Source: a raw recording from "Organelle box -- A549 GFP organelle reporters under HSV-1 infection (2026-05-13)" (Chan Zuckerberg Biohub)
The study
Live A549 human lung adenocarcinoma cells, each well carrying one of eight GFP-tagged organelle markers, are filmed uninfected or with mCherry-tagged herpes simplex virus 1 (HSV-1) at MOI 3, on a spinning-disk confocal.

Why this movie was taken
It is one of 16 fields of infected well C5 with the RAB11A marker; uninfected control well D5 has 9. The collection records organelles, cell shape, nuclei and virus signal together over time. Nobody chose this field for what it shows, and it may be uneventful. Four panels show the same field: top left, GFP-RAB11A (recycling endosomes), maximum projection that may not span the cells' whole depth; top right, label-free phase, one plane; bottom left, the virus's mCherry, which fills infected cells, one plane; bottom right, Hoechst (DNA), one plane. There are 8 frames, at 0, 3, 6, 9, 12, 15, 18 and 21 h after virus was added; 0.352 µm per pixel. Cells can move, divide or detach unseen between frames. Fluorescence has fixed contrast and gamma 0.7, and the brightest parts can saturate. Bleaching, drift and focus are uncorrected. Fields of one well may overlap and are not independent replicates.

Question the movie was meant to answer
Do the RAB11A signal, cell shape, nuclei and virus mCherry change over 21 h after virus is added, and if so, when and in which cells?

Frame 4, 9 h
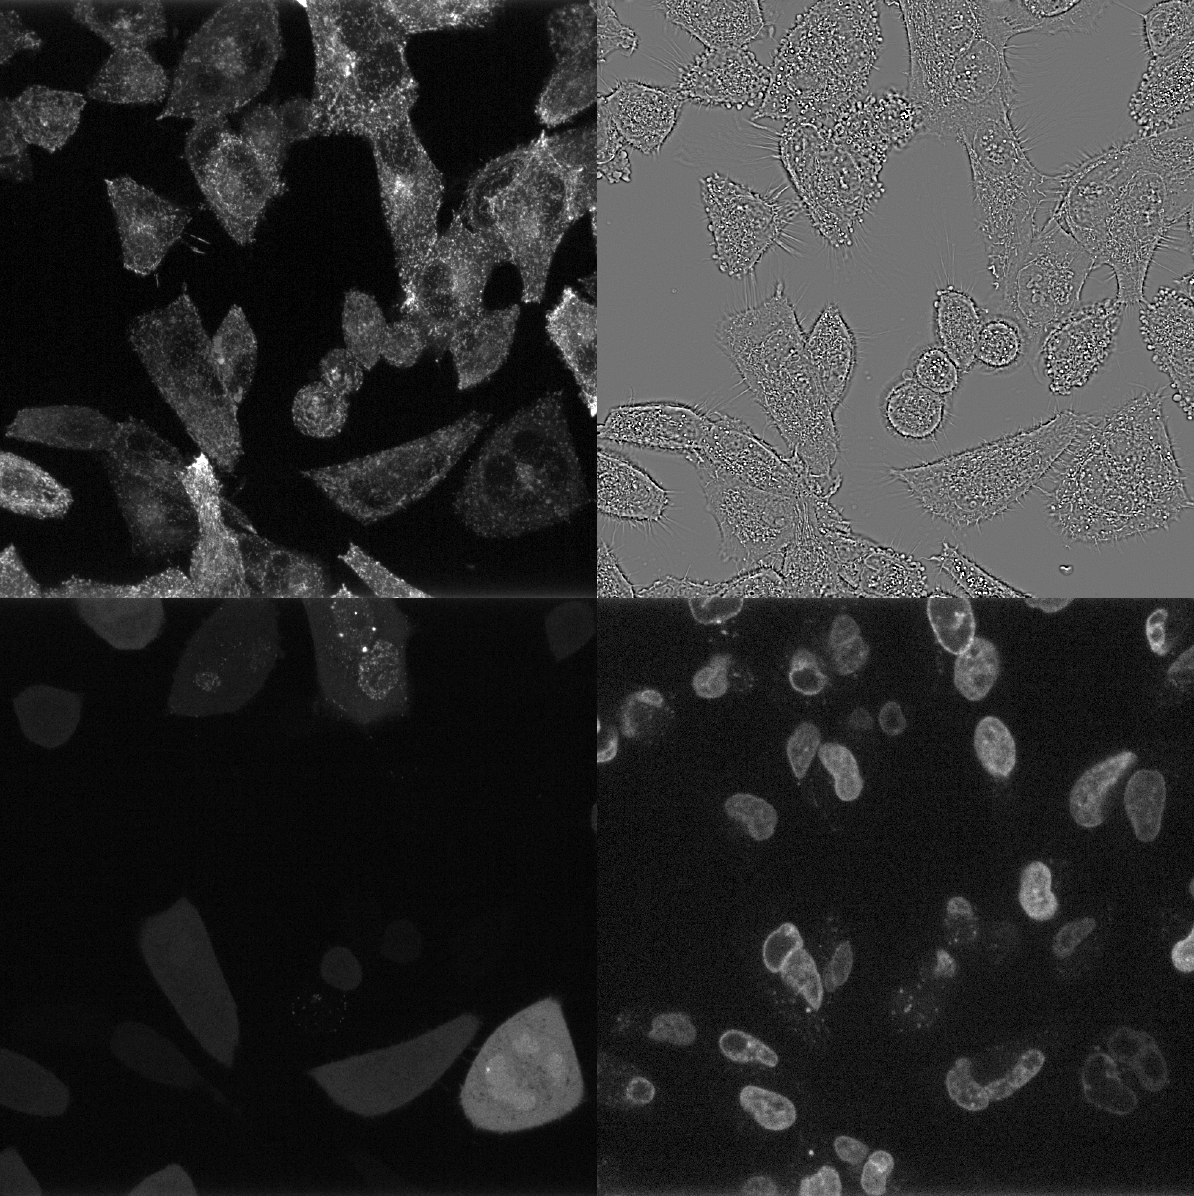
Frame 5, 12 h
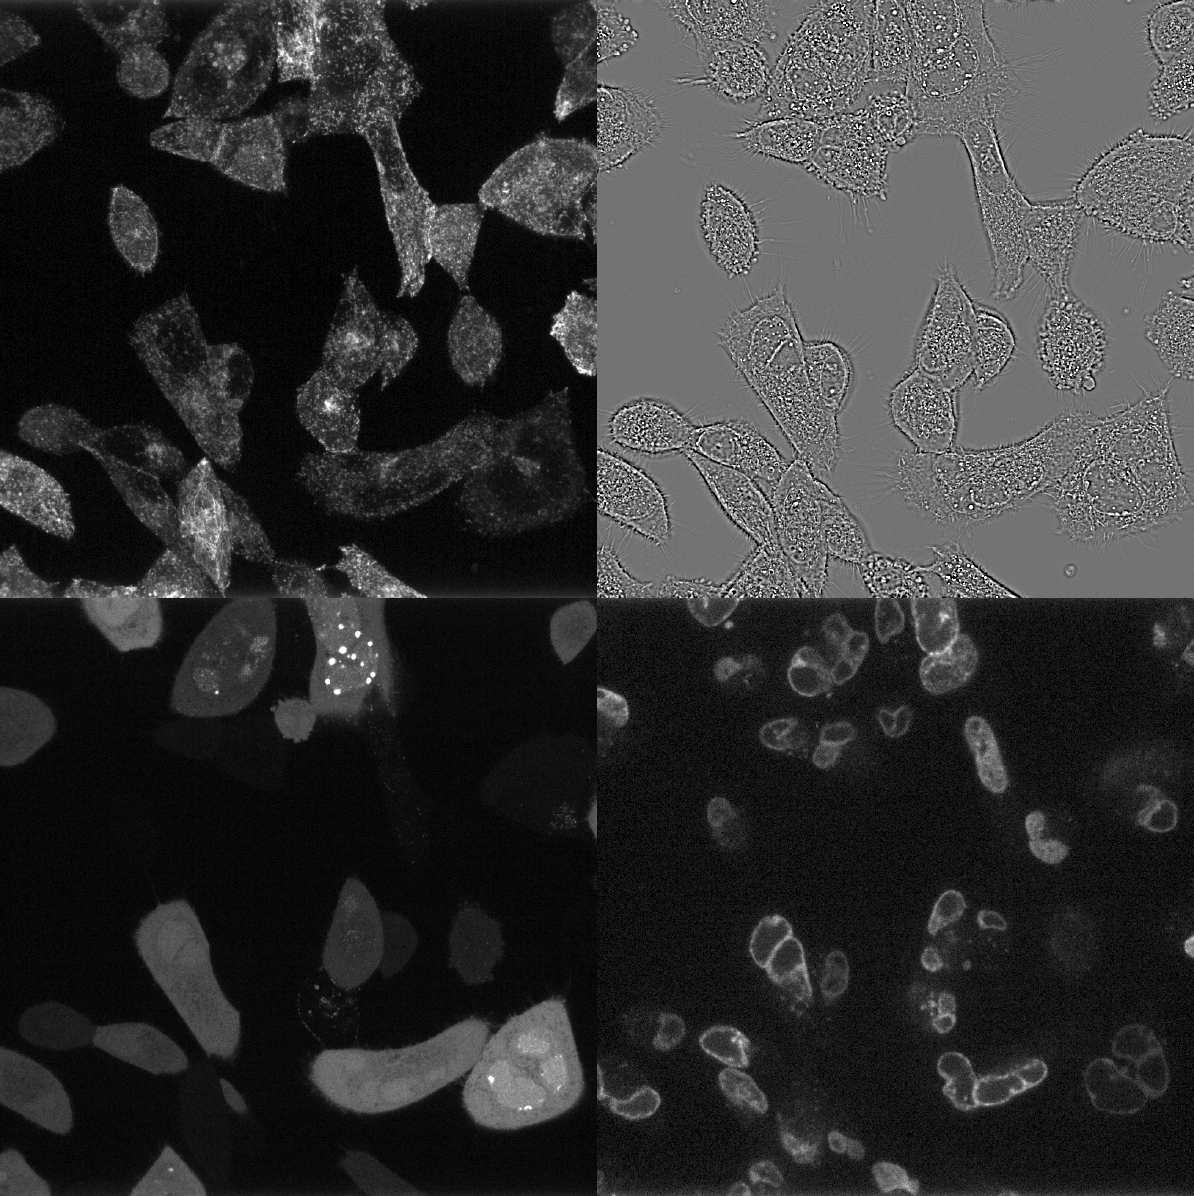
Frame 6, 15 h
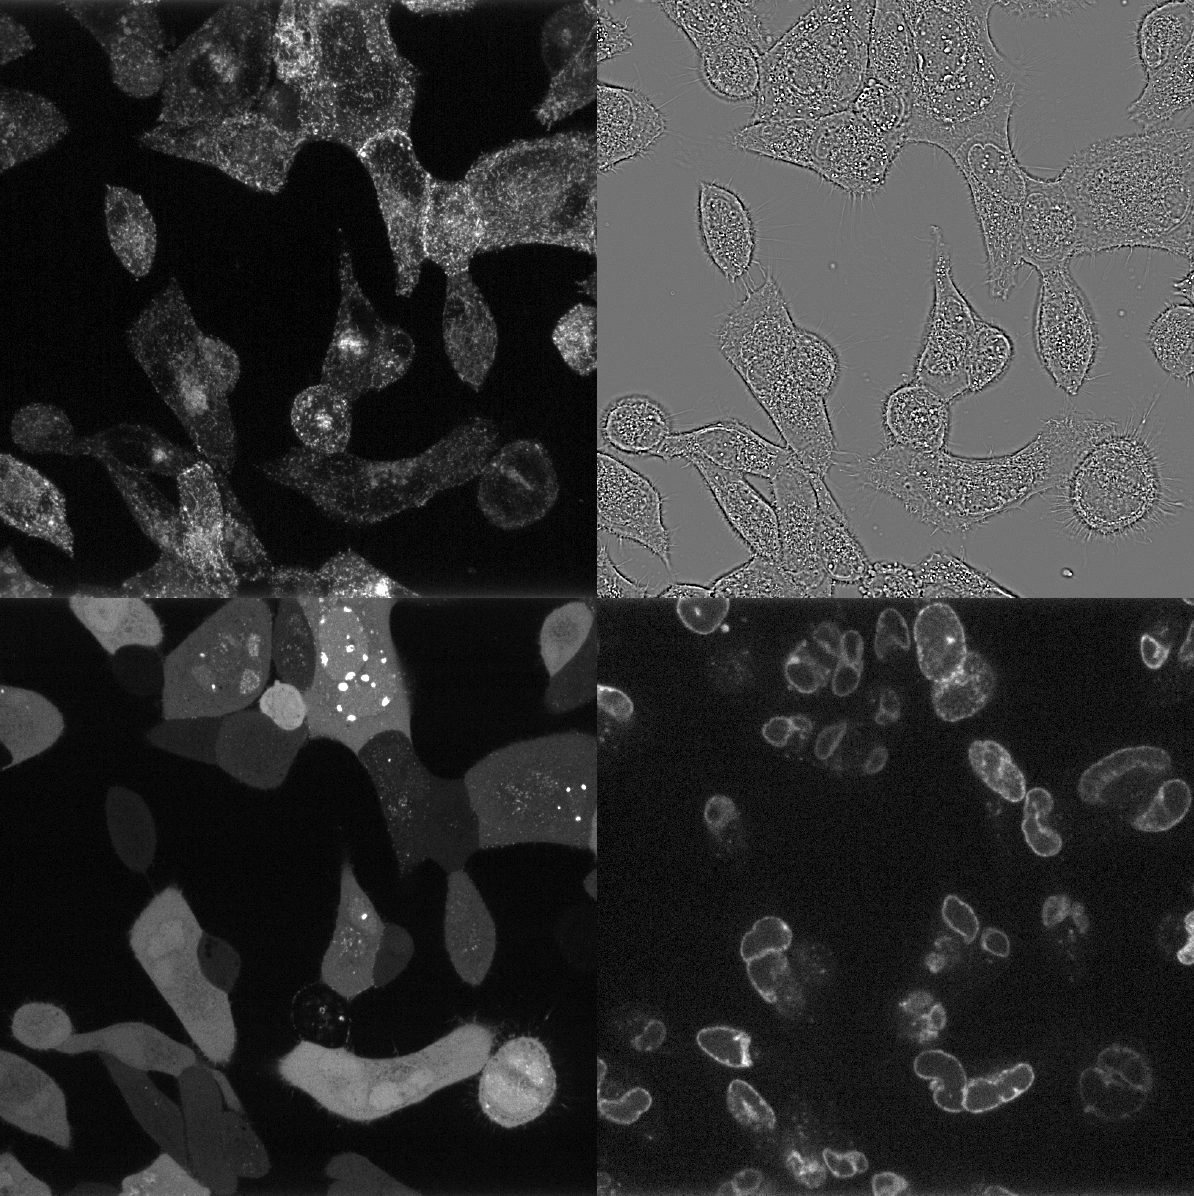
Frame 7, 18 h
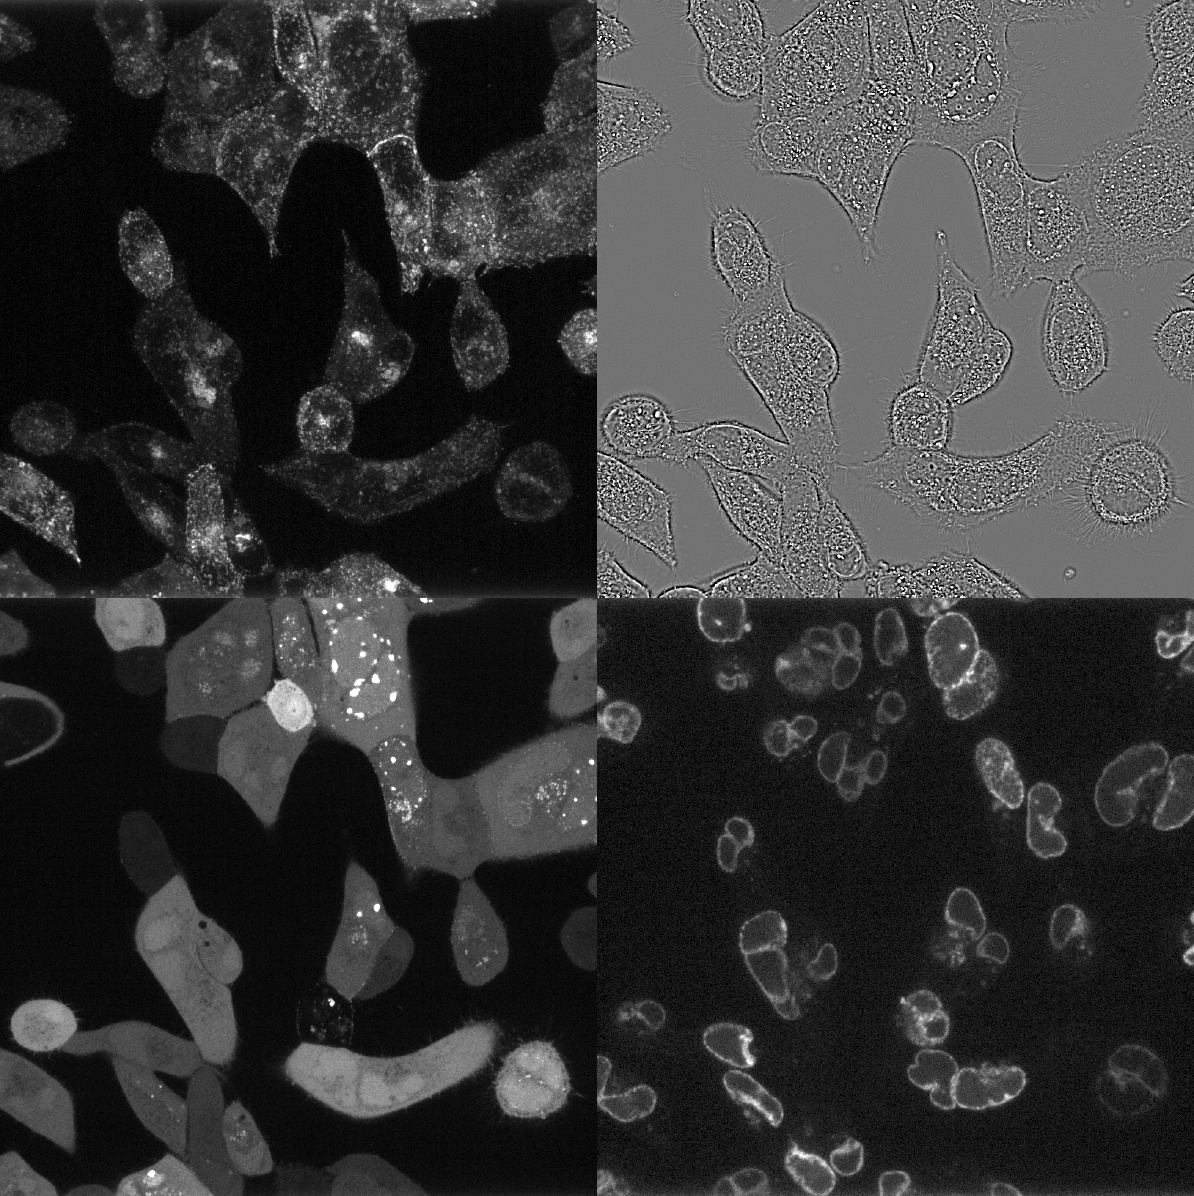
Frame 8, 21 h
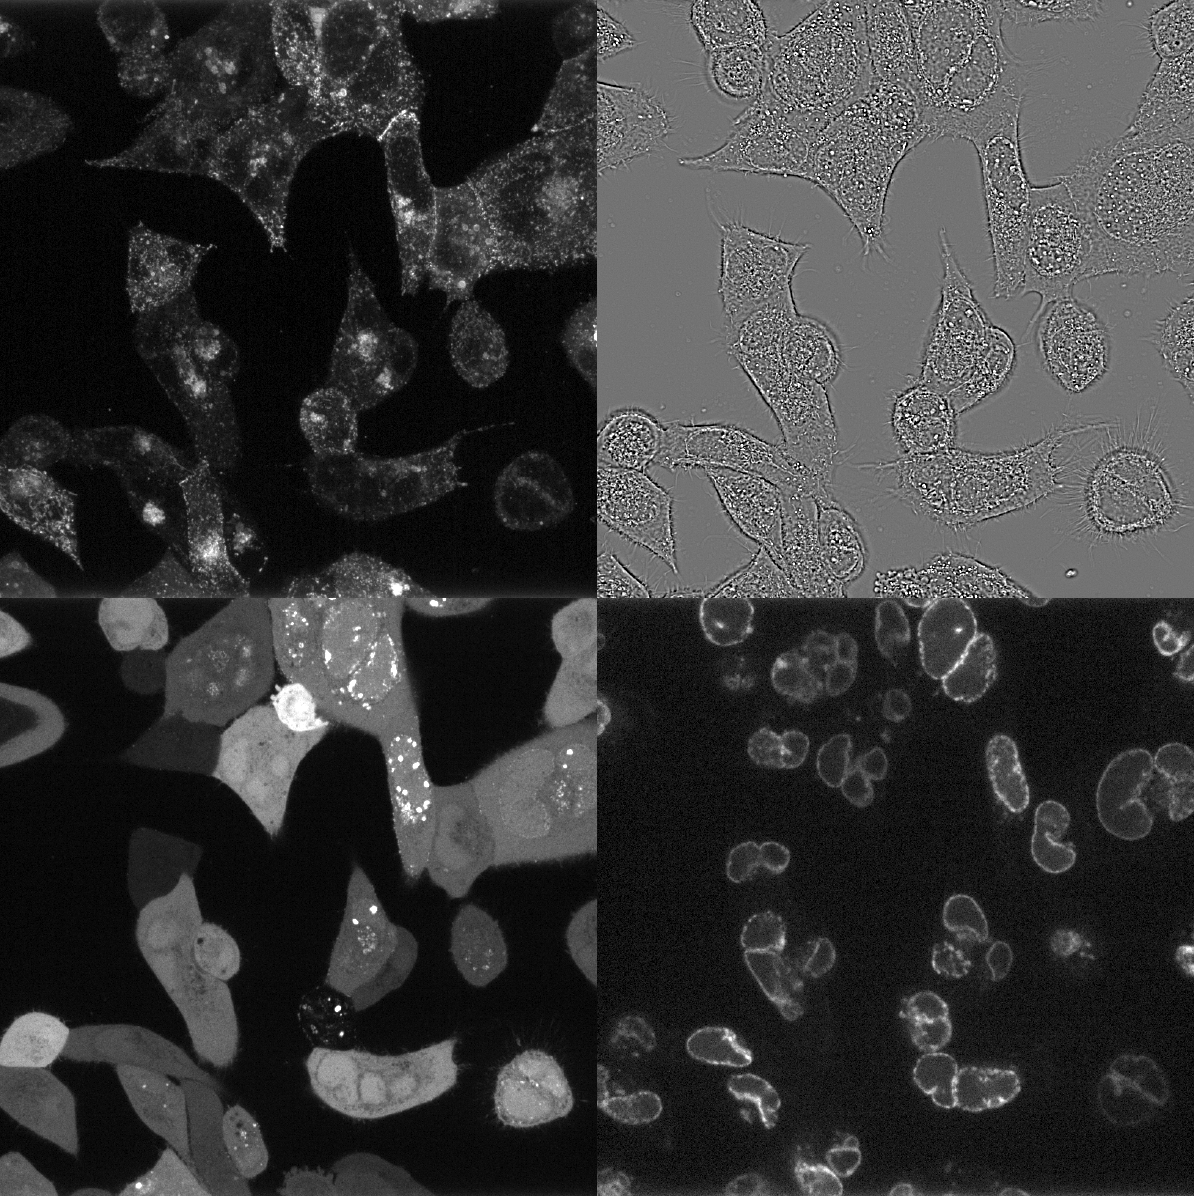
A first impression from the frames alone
Nuclear mCherry goes from fine speckles to large round foci to edge-associated foci, with a similar start repeated later in a second cell. Seen: the top cell has fine nuclear speckle at 9 h and about a dozen large foci at 12-15 h; by 21 h its foci lie along nuclear edges. The left bridging cell has fine specks at 15 h, bright foci at 18 h and more or larger ones at 21 h, so the first steps recur about 6 h later. Inference: nucleation and coalescence of viral protein or condensates, followed by displacement to the rim or export. In the top cell most foci sit in a nucleus still filled with chromatin, which does not fit a simple replication compartment. Reporter aggregation is the main alternative.

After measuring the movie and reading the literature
Herpes capsid-type clumps grow in infected nuclei
In 22 of 33 traceable herpes-infected nuclei the virus's red tag appeared as fine grains before bright clumps, which fits the known clumping of tagged viral capsid protein; a late move of the clumps to the nuclear edge was not shown.

Two parts of the finding fail or cannot be tested. A late move to the nuclear edge is not shown: pooled nuclei give 2.11 against 2.23 µm from the edge at 21 h (51 nuclei, p = 0.22), with only 18 h below 0.05 (p = 0.041, uncorrected), and isolated nuclei give p = 0.063 with slightly fewer foci than expected in the outer 1.5 µm. Fusion and export need faster z-stacks.

The foci themselves are real. In the top cell at 9 h one nucleus is filled with fine grains; at 12 h it has 11 bright foci, then 8 and 7 larger ones, then irregular pieces at 21 h. The first reader missed that this cell has two nuclei at different stages: the upper already had bright foci and marginated chromatin at 9 h. In the three outlined nuclei foci lie near the border well before 21 h. The bridging cell begins about 3-6 h later, with 56 faint nuclear spots at 15 h, then 11 and 17 bright foci; a group of its specks is outside the nucleus.

Across four infected fields of one well, 22 of 33 tracks were grainy before bright and 11 were not. Looking forward, 23 of 39 nuclei grainy at 12 h became bright and 15 did not. Two uninfected fields had no spots. Brightness separates the two classes, so rising expression makes part of this order. A measure independent of brightness rises early in two of the three outlined nuclei and falls in the third.

The best explanation is ordinary: tagged capsid protein, probably VP26, collecting in aggregates. Nagel (PMC3432071) reports single, grainy and aggregate stages, and aggregates that are not replication compartments. This fits Hoechst, which is not lower at foci in 11 of 11 nucleus-frames, though bleed-through is not excluded. The record does not name the tag, so identity and cause are inferred.

Two results sit badly with a simple capsid tag. Of 139 positive nuclei at 21 h, 65 have no bright focus, and 21 of those have almost no grains either. Single VP26-mCherry capsids prefer chromatin-poor regions in PMC8673650. A mixed stock or uneven late expression would explain the first. Clumping of free mCherry is less likely but open: focus number rises with diffuse level (rho 0.47), yet 11 of 36 of the brightest nuclei have no bright focus, and one nearly dark cell has 16 puncta.

The single planes rule out projection as the cause, but a change of plane could explain the 21 h break-up. What is left as new is one nucleus's late shape change, unproven.

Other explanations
1) Aggregation of soluble mCherry or of the reporter itself (0.15). For: diffuse mCherry fills cells; bright-focus number rises with diffuse level (rho 0.47). Against: 11 of 36 nuclei in the top quarter of diffuse signal have no bright focus, 9 of them below the level where saturation would hide foci; one cell has 13-16 puncta at a diffuse level of only 30-32.
2) Another mCherry-tagged viral protein, including one marking replication compartments (0.15 together; replication compartments about 0.05). For: nuclear and time-dependent. Against replication compartments: foci compact, Hoechst not low in 11 of 11. Stain needed, cannot be run.
3) Mixed stock or reporter variants (about 0.25, as an addition). For: nuclei with diffuse signal and neither bright nor three fine spots occur in all four infected fields (2/33, 4/27, 8/45, 7/34). Against: only 21 of 139 once fine grains are counted, and late or failed expression does the same; fine grains may also be missed in bright cells.
4) Focal-plane change: about 0.05 for the onset, since grains and foci appear in four infected fields at different times and never in two controls; about 0.4 for the 21 h change in shape and number. z-stack needed, cannot be run.
5) Brightness threshold or ramp: real contributor to the fine-to-bright order (see best explanation), not to the existence of foci.
6) Hoechst bleed-through into mCherry: unlikely; uninfected nuclei are blank in mCherry.
7) The cytoplasmic specks as a RAB11A-linked assembly site: not established. Pixel correlation in the bridging cell is 0.63, 0.81, 0.91 at 15-21 h, but shifted images reach 0.67, 0.78, 0.86, so cell shape explains most of it.

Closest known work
Nearest opened: PMC3432071 (Nagel 2012). Same: none, single, grainy, aggregate sequence; 25% of nuclei with aggregates at 6 h and 70% at 10 h for a GFP tag, first few by 12 h for the untagged virus; aggregates not replication compartments and often without capsids. Differs: Vero cells, fixed time points, MOI 10. Left as new: only following single A549 nuclei every 3 h, and the unproven late edge-hugging pieces.
PMC8673650 (Aho 2021; opened in part): VP26-mCherry HSV-1 with Hoechst on a spinning disk, 4-12 h. Differs: single capsids, mainly in chromatin-poor regions.
PMC4664988 (opened in part): review calling assemblons dead-end capsid-protein aggregates that depend on the tag.
PMC12716837 (opened in part): eYFP-VP26 capsid clusters called assemblons in mutants.
PMC7948757 (opened in part): gC-mCherry is first juxtanuclear; VP26-eYFP/gM-mCherry filmed live.
de Oliveira 2008: seen only as a citation, not opened.

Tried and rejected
First automatic segmentation merged the two top nuclei and flagged noise; discarded, replaced by hand outlines.
Pooled edge test, all nuclei with three or more bright foci, 9-21 h: p 0.55, 0.11, 0.22, 0.041, 0.22; at 21 h 51 nuclei, 505 foci, 2.11 v 2.23 µm, fraction within 1.5 µm 0.38 v 0.37. Only 18 h passes 0.05, uncorrected (1.94 v 2.18 µm, fraction within 1.5 µm 0.39 v 0.38).
Isolated convex nuclei, 12-21 h: p 0.069, 0.46, 0.58, 0.063; at 21 h 13 nuclei, 8 of 13 edge-ward, fraction within 1.5 µm 0.25 v 0.29, the wrong way. The same test reads the bridging nucleus as edge-ward at 21 h (1.90 v 2.75 µm), so it can see a case, but weakly; a small bias is not excluded.
Grain-first with duplicates: 23 of 36; deduplicated 22 of 33.
RAB11A overlap: not above shifted images convincingly.
No projection or averaging made the foci: mCherry and Hoechst are single planes. Size reduction, gamma and saturation can merge neighbouring foci and flatten cores; one plane can hide or reveal foci between frames.

